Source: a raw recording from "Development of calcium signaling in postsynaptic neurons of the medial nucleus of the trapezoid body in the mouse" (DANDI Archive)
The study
The MNTB is a relay of glycinergic neurons in the auditory brainstem, each driven by a giant glutamatergic synapse, the calyx of Held. The authors image calcium in brainstem slices from mice aged one day to three weeks, spanning hearing onset at about day 12, while giving transmitter receptor agonists or trains of electrical stimuli.

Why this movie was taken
It is one raw recording of many, collected to compare calcium signalling across ages and receptors, and was not chosen for what it shows. A slice from a postnatal day 7 mouse (sex not recorded) receives DHPG, an agonist of group I metabotropic glutamate receptors; time and dose are not stored. Widefield GCaMP fluorescence brightens as calcium rises. Left: fluorescence, fixed contrast, not corrected for bleaching. Right: dF/F against each pixel's first 40 s, roughly corrected for bleaching; black -5.7%, dark grey none, white +17.2%. 199 frames, about 3 s apart, 0 to 595 s; pixels binned 3x3, scale not recorded. Motion is not corrected: paired light and dark edges suggest movement, slowly darkening cells may be bleaching, and horizontal bands or uniform shifts may be optical. The view may be rotated or mirrored.

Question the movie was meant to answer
Does calcium change in cells of the day 7 MNTB during a recording with DHPG, and if so when, where and for how long?

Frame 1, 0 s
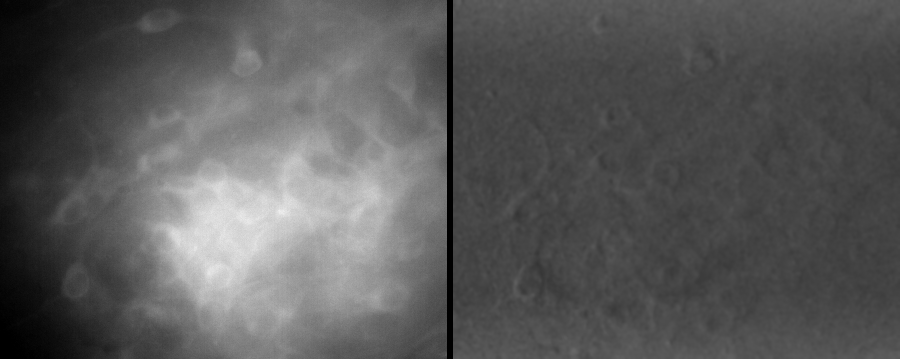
The slice holds the postnatal day 7 MNTB, a cluster of glycinergic principal neurons that turn excitation from the opposite ear into precisely timed inhibition. At this age, known from other work, each neuron is acquiring its single giant calyx of Held. Hearing has not begun, so the intact circuit is driven by spontaneous cochlear bursts, an input that slicing removes.

DHPG bypasses the synapse's fast AMPA and NMDA receptors. It activates mGluR1 and mGluR5, which typically couple through Gq and phospholipase C to IP3, releasing calcium from the endoplasmic reticulum, sometimes with added entry across the membrane. A response could therefore be slow, prolonged or oscillatory. Astrocytes can carry mGluR5 too, so cell identity will matter.

For now the cells sit near their resting calcium. GCaMP outlines a few rounded somata with paler rims and dimmer centres, as expected if the sensor is kept out of the nucleus, while other somata appear as dark ovals in glowing neuropil, probably expressing little sensor. The intense central haze reflects sensor abundance and out-of-focus tissue, not necessarily high calcium. In dF/F no soma stands out as filled; the thin light-dark edges around some cells fit slight tissue movement rather than calcium signals.

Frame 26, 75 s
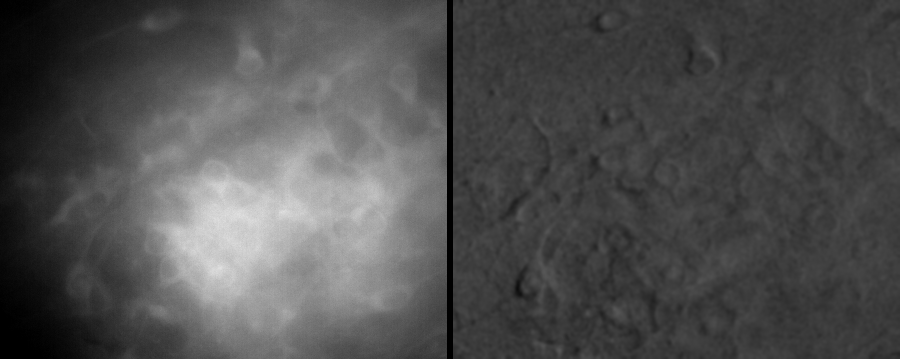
The MNTB cells show no clear calcium response by 75 s. Store release through mGluR1 or mGluR5 should brighten a soma's cytoplasm over seconds, perhaps spreading into its processes. Instead, paired light and dark rims strengthen gradually from about 36 s around many somata and fibres at once, with no cell-by-cell onset.

The slice is probably settling or swelling, which carries cells through the focal plane: the rounded soma at the dim edge of the nucleus loses its crisp outline, while weakly labelled somata on the opposite side become better defined. The darkening crescent beside that fading soma therefore cannot be read as falling calcium, nor can the pale rims be read as calcium entry.

This quiet stretch does not show that the neurons lack group I receptors, because DHPG may not have reached them yet. It also shows no spontaneous calcium transients large enough to stand out at this sampling rate, although small or brief ones could be missed.

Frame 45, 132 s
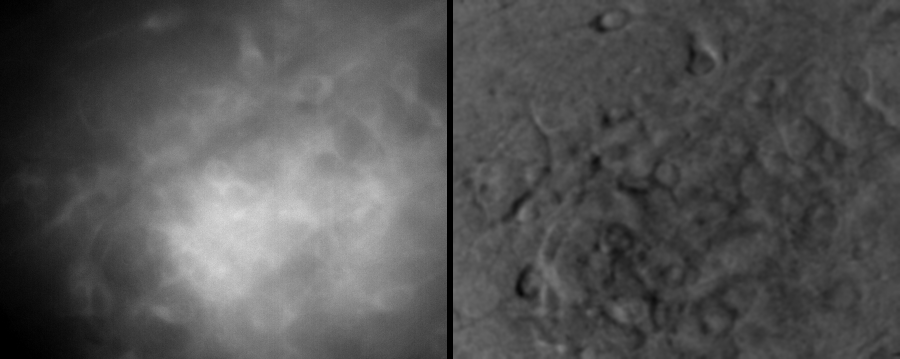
The MNTB cells still show no convincing response to DHPG by 132 s. Group I receptor signalling would be expected to give individual somata their own onset, with the cytoplasm brightening over seconds and then decaying or oscillating. Instead the existing relief deepens slowly across neurons and fibres together, and the rounded soma in the bright core loses its outline while a ring-shaped soma toward the better-defined side becomes clearer. That exchange supports continued tissue movement through focus.

In the bright core, one soma darkens as a ring around a less changed centre. Its sensor-filled cytoplasm is probably leaving focus around a nucleus that holds little sensor, so falling calcium need not be involved. The forked process beside the dark crescent, and a pale soma near it, brighten gradually and stay so. A slow calcium rise there cannot be excluded, but neither shows a distinct onset.

The dimming at 123 s affects most of the tissue together and is probably optical. The lightening in the last frame is different: it reaches about 2% in the dimmest margin and is almost absent from the sensor-rich core. That is the wrong place for calcium in the labelled cells, and fits light added from outside them.

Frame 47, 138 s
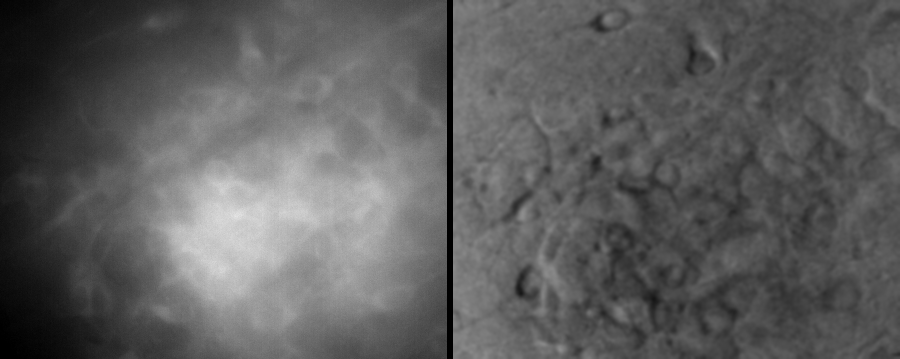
The MNTB cells still give no recognisable response to DHPG. Between 132 and 138 s dF/F lightens smoothly across the tissue, most at the dim margin of the nucleus and least in the sensor-rich core. No soma or process leads it: the forked process, the pale soma near it and the darkened ring-shaped soma all keep about the same contrast against their surroundings.

A group I receptor response should be strongest in cells that carry both receptor and sensor, and should start at different times in different cells. A lift that passes through cell borders and is proportionally larger where resting fluorescence is low fits a little added background light better, so it is probably optical. A weak calcium rise in out-of-focus neuropil or astrocytes could also look diffuse and cannot be excluded; cell-by-cell brightening following this lift would favour that reading. The unchanged relief suggests the tissue barely moved over these six seconds.

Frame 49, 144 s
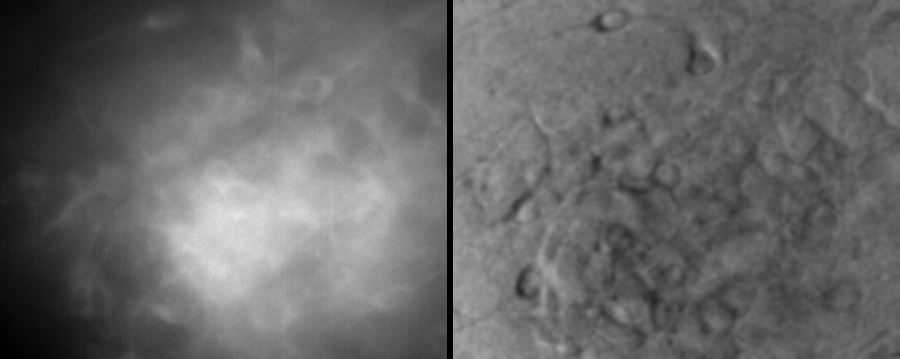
The MNTB cells remain without a recognisable calcium response at 144 s. The smooth lift in dF/F continues through 141 and 144 s, again greatest over the dim margin and smallest over the sensor-rich core, but no soma or process brightens out of it. The pale soma with its thin process at the margin, the ring-shaped somata and the forked process all keep their outlines and local contrast.

Cell-by-cell brightening, which would have favoured a calcium origin for this lift, has therefore not followed so far. Receptor-driven store release would probably have distinguished some responding somata from their neighbours by now, so added background light remains the better explanation. A weak, diffuse rise in out-of-focus neuropil or glia is still possible. The steady relief shows little new tissue movement, so a strong somatic response in focus should have been visible; whether DHPG has arrived is still unknown.

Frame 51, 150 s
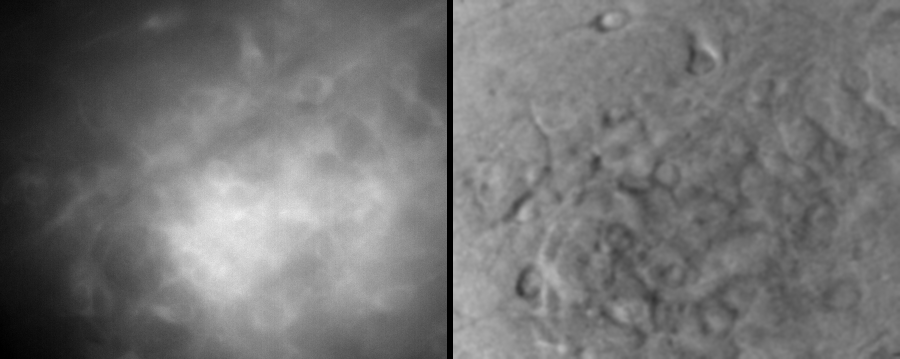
A first cell of its own may now be answering: from 147 to 150 s the pale soma with the thin process, at the dim margin of the nucleus, gains on its surroundings after holding flat. An elongated cell beside the oblique band, and another bordered by the margin's dark stripe, gain about as faintly. Calcium released from stores through group I receptors could begin this way, but the gains are small and one frame old, so they need to grow.

The diffuse lift in dF/F meanwhile includes the sensor-rich core. From 144 to 150 s the core gains about 1.7 points against 1.4 in the far margin, and in absolute light it gains nearly twice as much. Evenly added background light should not do that. A weak calcium rise spread through out-of-focus cells, dendrites or glia could, as could a change in excitation light. The ring-shaped soma in the core keeps its dark rim and lightens only along with the neuropil.

The added light that came first to the margin therefore probably now has a tissue signal on top of it. Drift over these six seconds is too small to explain either change.

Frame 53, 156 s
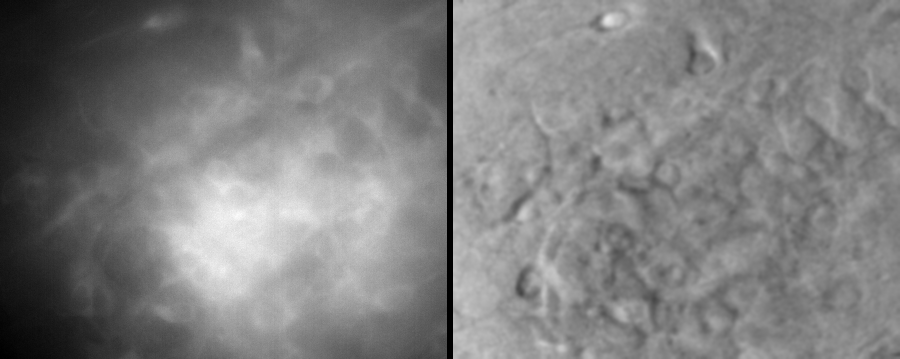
Several cells now raise calcium together. From 150 to 156 s the pale soma with the thin process fills clearly in dF/F, the process rising from the neighbouring soma brightens, and so do the elongated cell beside the oblique band, the cell cluster within the band and angular cells beyond the core. Each gains on the tissue around it as a filled shape, without the paired dark edge that sideways movement would give, and the tissue is drifting little faster than before.

Store release through group I receptors fits this well: cytoplasm fills over a few seconds, by different amounts in different cells. A stronger excitation light would scale every labelled cell alike, yet the round, ring-shaped somata of the core and its far side change little. Responding cells include spindle-shaped and process-bearing ones, so some may be astrocytes or non-principal neurons; in cultured astrocytes DHPG raises calcium through mGluR5 (PMC10886878).

The diffuse lift continues through margin and core. Blurred light from responding cells above and below focus probably now contributes to it in the core.

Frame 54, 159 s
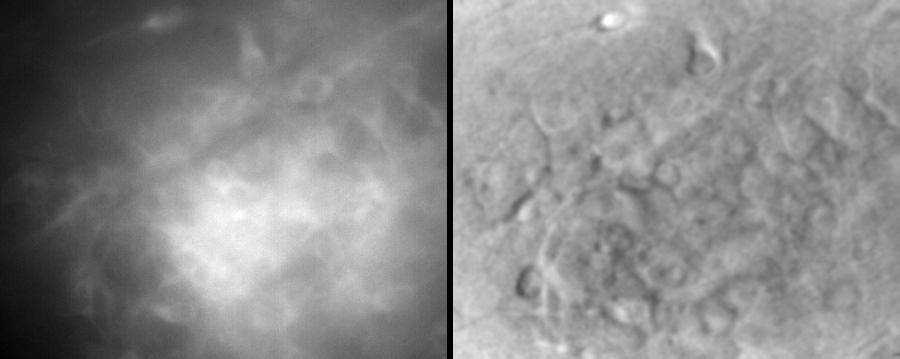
The calcium rise spreads to more of the MNTB between 156 and 159 s. The pale soma at the margin pulls further ahead, reaching about 15% in dF/F against 9 to 10% around it, and about eighteen separate patches now stand above their earlier contrast: whole cells, processes and clusters in the oblique band, around the core and beyond it. Such near-synchronous filling in scattered cells fits an agonist reaching them all at about the same time and acting on each cell's own stores.

The tissue as a whole also takes a step up in dF/F, but that step is not led by the sensor-poor margin. The dimmest tissue gains least (about 0.8 points), the core and oblique band about 1.2 to 1.3, and the largest gains lie near the edges of the field in bands that are probably optical.

The round somata with dark nuclei in and beside the core remain little changed, and the darkened ring-shaped soma keeps its rim. Low receptor or sensor content could explain that, as could a position just out of focus. The cells filling are therefore not a simple sample of the principal neurons.

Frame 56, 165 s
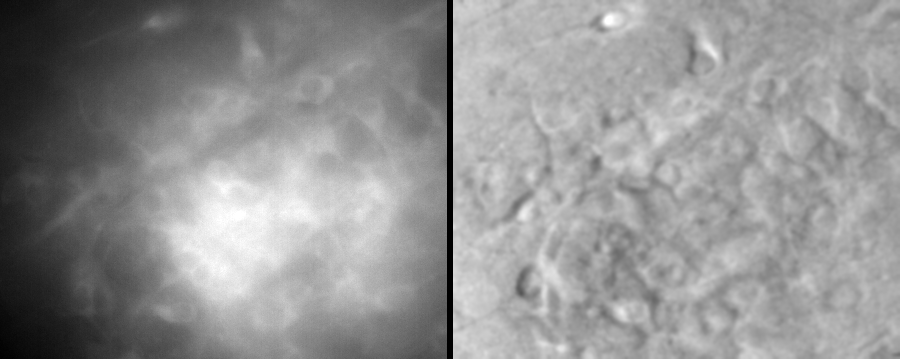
The calcium response reaches its height in the first cell while others are still filling. The pale soma at the margin peaks at about 159 to 162 s and has begun to slip by 165 s, whereas the cluster in the oblique band, the angular cell beyond the core and several patches around the core go on rising. Peaks at different times are expected if each cell releases and clears calcium on its own, and are hard to produce with changing illumination.

From 159 to 165 s the core and band also lighten as a whole, by about 1.8 and 2.0 points, faster than the margin at about 1.1 to 1.2. Many responding cells, blurred together by widefield imaging, would produce this, and neuropil, dendrites and glia may contribute. One small patch between somata in the core starts to brighten only now.

Store release through group I receptors remains the likely mechanism, with added entry across the membrane possible. The sideways drift of the tissue is a little faster than in the first two minutes, but it would pair light edges with dark ones rather than fill whole cells.

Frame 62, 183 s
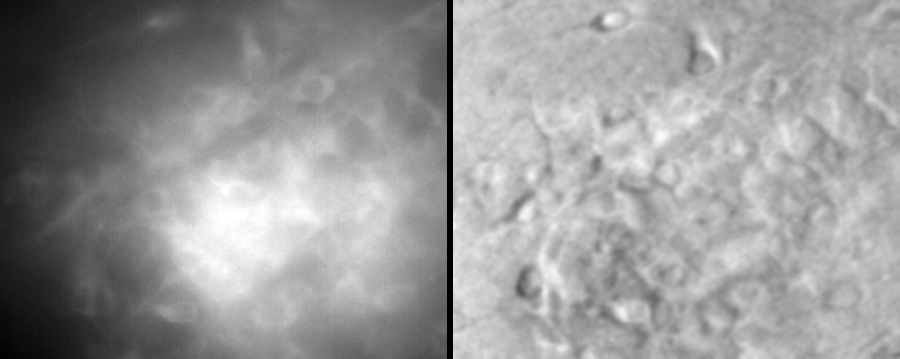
The calcium rise in the MNTB reaches a plateau in the oblique band and core while the first responder is already recovering. Band and core climb quickly to about 171 to 174 s and then hold to 183 s at about 12% and 10%. The pale soma at the margin loses more than half of its gain over the surroundings between 162 and 183 s, as if stores had emptied or receptors desensitised and pumps were clearing its cytoplasm.

Other cells come in late. A patch between somata in the core rises from about 165 s and levels off by about 174 s, and another near the margin starts around 168 s. Staggered onsets like these fit separate cells or processes, each with its own threshold or drug access.

The whitest patch in the band also keeps gaining on its neighbours. There movement probably adds to calcium, because the tissue is drifting sideways and this patch lies against a dark edge. Far from the nucleus dF/F creeps up by only about one point, so the added background light has nearly settled.

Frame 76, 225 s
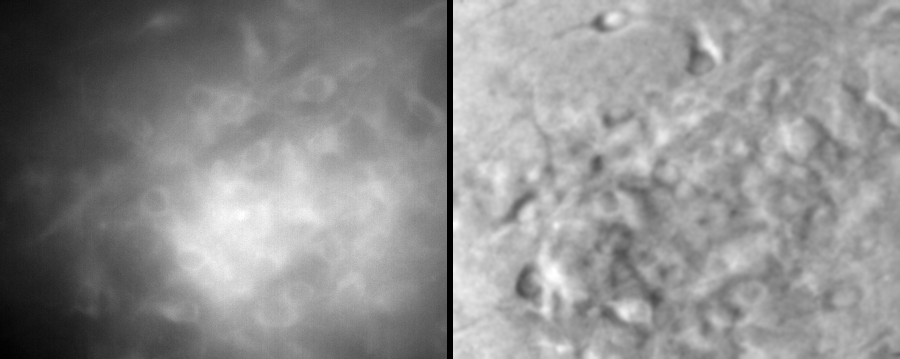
The calcium response is decaying through the MNTB. From about 186 s, dF/F falls gradually in the core (9.7 to 7.5%) and oblique band (12 to 10%), while the tissue furthest from the nucleus stays near 12% apart from brief flickers. A loss confined to sensor-rich tissue fits calcium being pumped out of cells as release wanes, although bleaching and drift could contribute.

Single cells follow the same course at different speeds. The pale soma at the margin has lost most of its gain by 225 s, as have the elongated cell beside the band and the angular cell beyond the core; the band's cell cluster falls least. A single rise and decay of about a minute, without oscillation, suggests a brief release rather than sustained entry in most of these cells.

The far tissue's steady level shows that whatever raised the whole field is still present. If that light came in with the drug solution, the cells are recovering while DHPG remains, as desensitisation or store depletion would allow. Sideways drift is at its fastest here, so the brightening beside the forked process and the band's lasting bright patch cannot be read as calcium.

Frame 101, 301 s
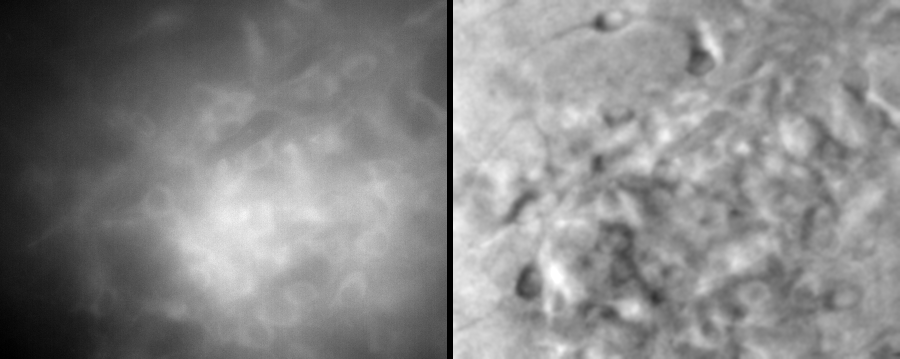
The MNTB cells show no new calcium response between 225 and 301 s. The core settles near 7% in dF/F by about 235 s and falls little further, while the margin furthest from it stays near 12%. The extra gain that set core and band apart from the rest of the tissue has largely gone, so calcium in most responding cells has probably returned towards rest. No soma fires again, oscillates or fills independently, even though the field-wide lift persists.

Tissue movement explains most of the local change. Fibres along the oblique band gain crisp paired streaks, and a soma beyond the core sharpens as the dark ring inside the core deepens. The crescent beside the forked process broadens into a dark oval while the process stays bright, as neighbouring structures shifting through focus would do.

The pale soma at the margin ends with less contrast than it had before its response. Recovery alone should stop at the resting level, so drift through focus accounts for the last part of its fading.

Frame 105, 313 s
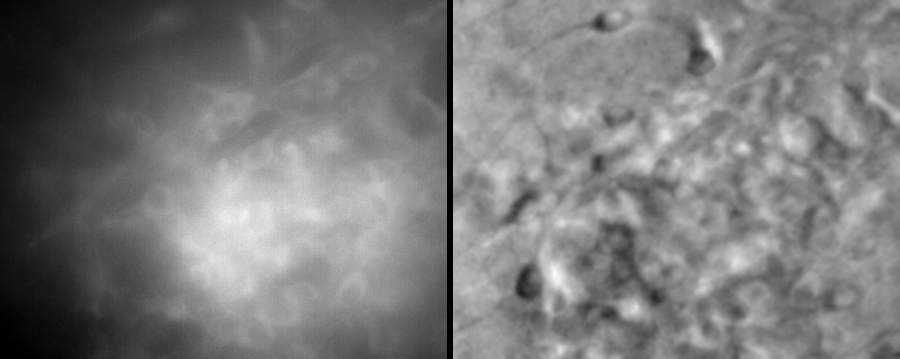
The MNTB cells show no new calcium response over these twelve seconds, but the light that lifted the whole field begins to leave. From 307 to 313 s, dF/F drops in two steps, by about 3.6 points across the dim margin and its nearly cell-free tissue and about 1 point in the sensor-rich core. The close-set cells, the fine fibre and the dark stripe in the margin all darken together and keep their local contrast, so no cell leads the change. Calcium clearance should follow cells carrying sensor and differ between them; a loss of background light, proportionally larger where resting fluorescence is low, fits better.

This is the reverse of the margin-first lift that began at 132 s, about three minutes earlier. Other day 7 slices given DHPG show a similar lift and fall lasting two to three minutes, most evident outside the nucleus, so the light probably comes and goes with the drug solution. If so, the cells that filled from about 150 s did so soon after DHPG arrived and had mostly recovered before it left.

Cell outlines barely move, so focus drift contributes little here.

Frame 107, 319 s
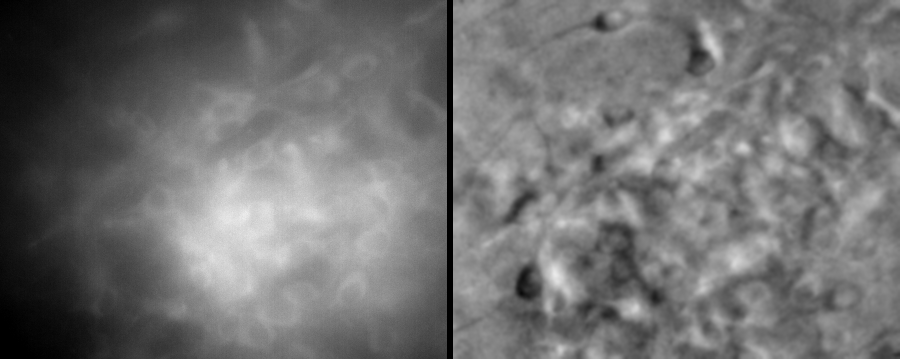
The MNTB cells again show no calcium response of their own between 313 and 319 s. The fall in dF/F that began before 313 s continues in two smaller steps, mostly across the dim margin and its nearly cell-free tissue, while the sensor-rich core changes little. In the margin, the close-set pale cells, the fine curved fibre and the dark stripe all dim with their surroundings and keep their local contrast.

Calcium being pumped out of cells after store release should differ from cell to cell and follow the sensor, so continued loss of background light remains the better reading. A small decline in out-of-focus neuropil or glia cannot be excluded. The margin still reads above its starting level, but that residue is weak evidence for raised calcium, given how readily it shifts as a block.

The oblique band's pale cells neither rebound nor oscillate, and steady outlines show little new movement.

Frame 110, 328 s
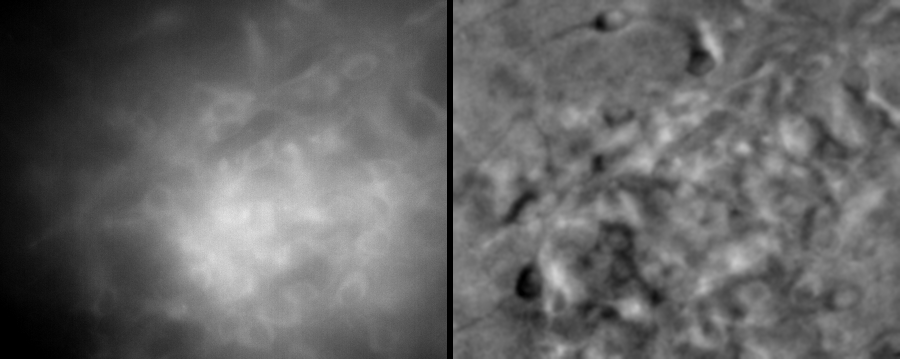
The MNTB cells still show no calcium response of their own between 319 and 328 s. The stepwise fall in dF/F goes on, most clearly from 325 to 328 s, and again covers the dim margin and its nearly cell-free tissue more than the sensor-rich core. The close-set pale cells, the fine curved fibre and the dark stripe darken with the tissue around them. Calcium clearance should separate responding cells from their neighbours, so falling background light remains the better reading, with a small decline in neuropil or glia not excluded.

The oblique band's cells and fibres stay paler than their surroundings. If that were calcium still raised since 165–183 s, it would probably need continued entry, for example through store-operated channels, after the first store release. The paired streaks there since 301 s make a lasting focus shift at least as likely, so the contrast cannot be used to time a DHPG response.

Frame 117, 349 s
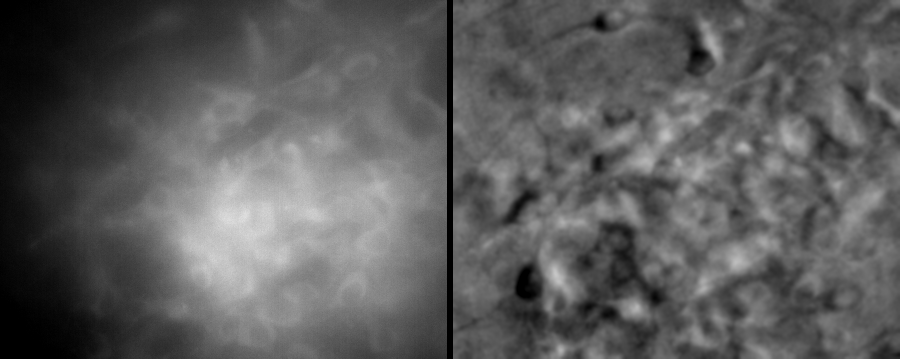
The MNTB cells show no calcium response of their own between 328 and 349 s. After a slight lightening at 331 s, dF/F resumes its stepwise fall, still deepest in the dim margin and its nearly cell-free tissue and small in the sensor-rich core. The close-set pale cells, the fine curved fibre and the dark stripe sink with the tissue around them and keep their local contrast, so falling background light remains the better reading.

Outlines are nearly fixed over these 21 seconds, so a strong store-release transient or slow oscillation in an in-focus, sensor-filled soma should have stood out, as the filling from about 150 s did; none does. The oblique band's cells also stay pale without a separate decay. That steadiness suits a lasting focus offset at least as well as calcium held up by continued entry. If the falling light marks the drug solution washing out, its removal evokes no rebound in the cells.

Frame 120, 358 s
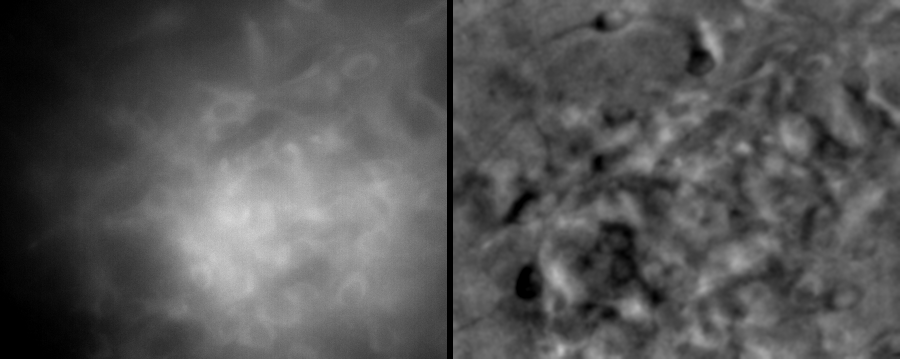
The MNTB cells still show no calcium response of their own between 349 and 358 s, but the fall in dF/F now clearly includes the sensor-rich core. It proceeds in steps, with a marked one from 355 to 358 s. The core's ring-shaped soma and its paler neighbours darken along with the dim margin, the fine curved fibre and nearly cell-free tissue, all keeping their local contrast.

A similar fractional loss in sensor-rich and sensor-poor tissue fits weaker excitation light better than the loss of added background I favoured through 349 s, which should spare the core; both may contribute. Calcium clearance after store release would be expected to differ between cells, though a small decline in neuropil or glia could be hidden in the shared fall.

Outlines hold steady, so movement is not the cause. The oblique band dims with its surroundings too, so this drop cannot mark the end of a DHPG response.

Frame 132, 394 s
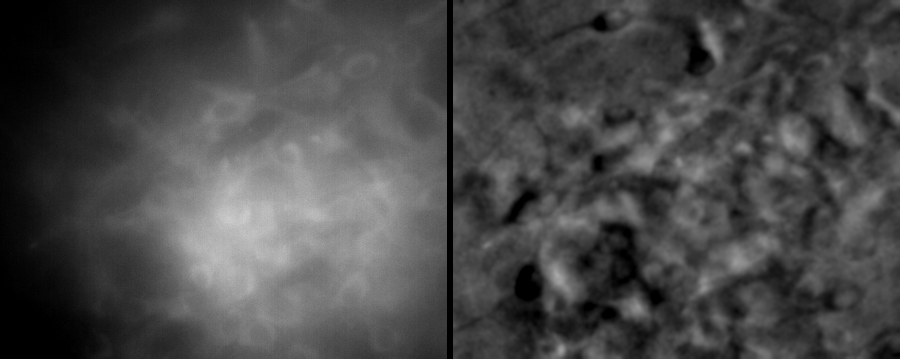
The MNTB cells show no calcium response of their own between 358 and 394 s. The shared fall in dF/F continues unevenly, with darker steps near 364 and 394 s and little net change between them. Sensor-rich core, dim margin and the cells beyond the core all take part. There, the elongated pale area, the ring-shaped soma beside it and the dark stripe keep their outlines and relative contrast. Calcium clearance should separate responding cells from silent neighbours, so weaker excitation or uncorrected bleaching remains more likely, although a small neuropil or glial decline could be hidden.

The margin's nearly cell-free tissue now reads close to its starting level, so its earlier surplus has largely gone. What stays raised is local: the oblique band and the elongated pale area, both bordered by dark structures. Continued calcium entry could sustain such patches, but their nearly fixed pattern fits a lasting focus offset at least as well. No soma oscillates or shows a second rise.

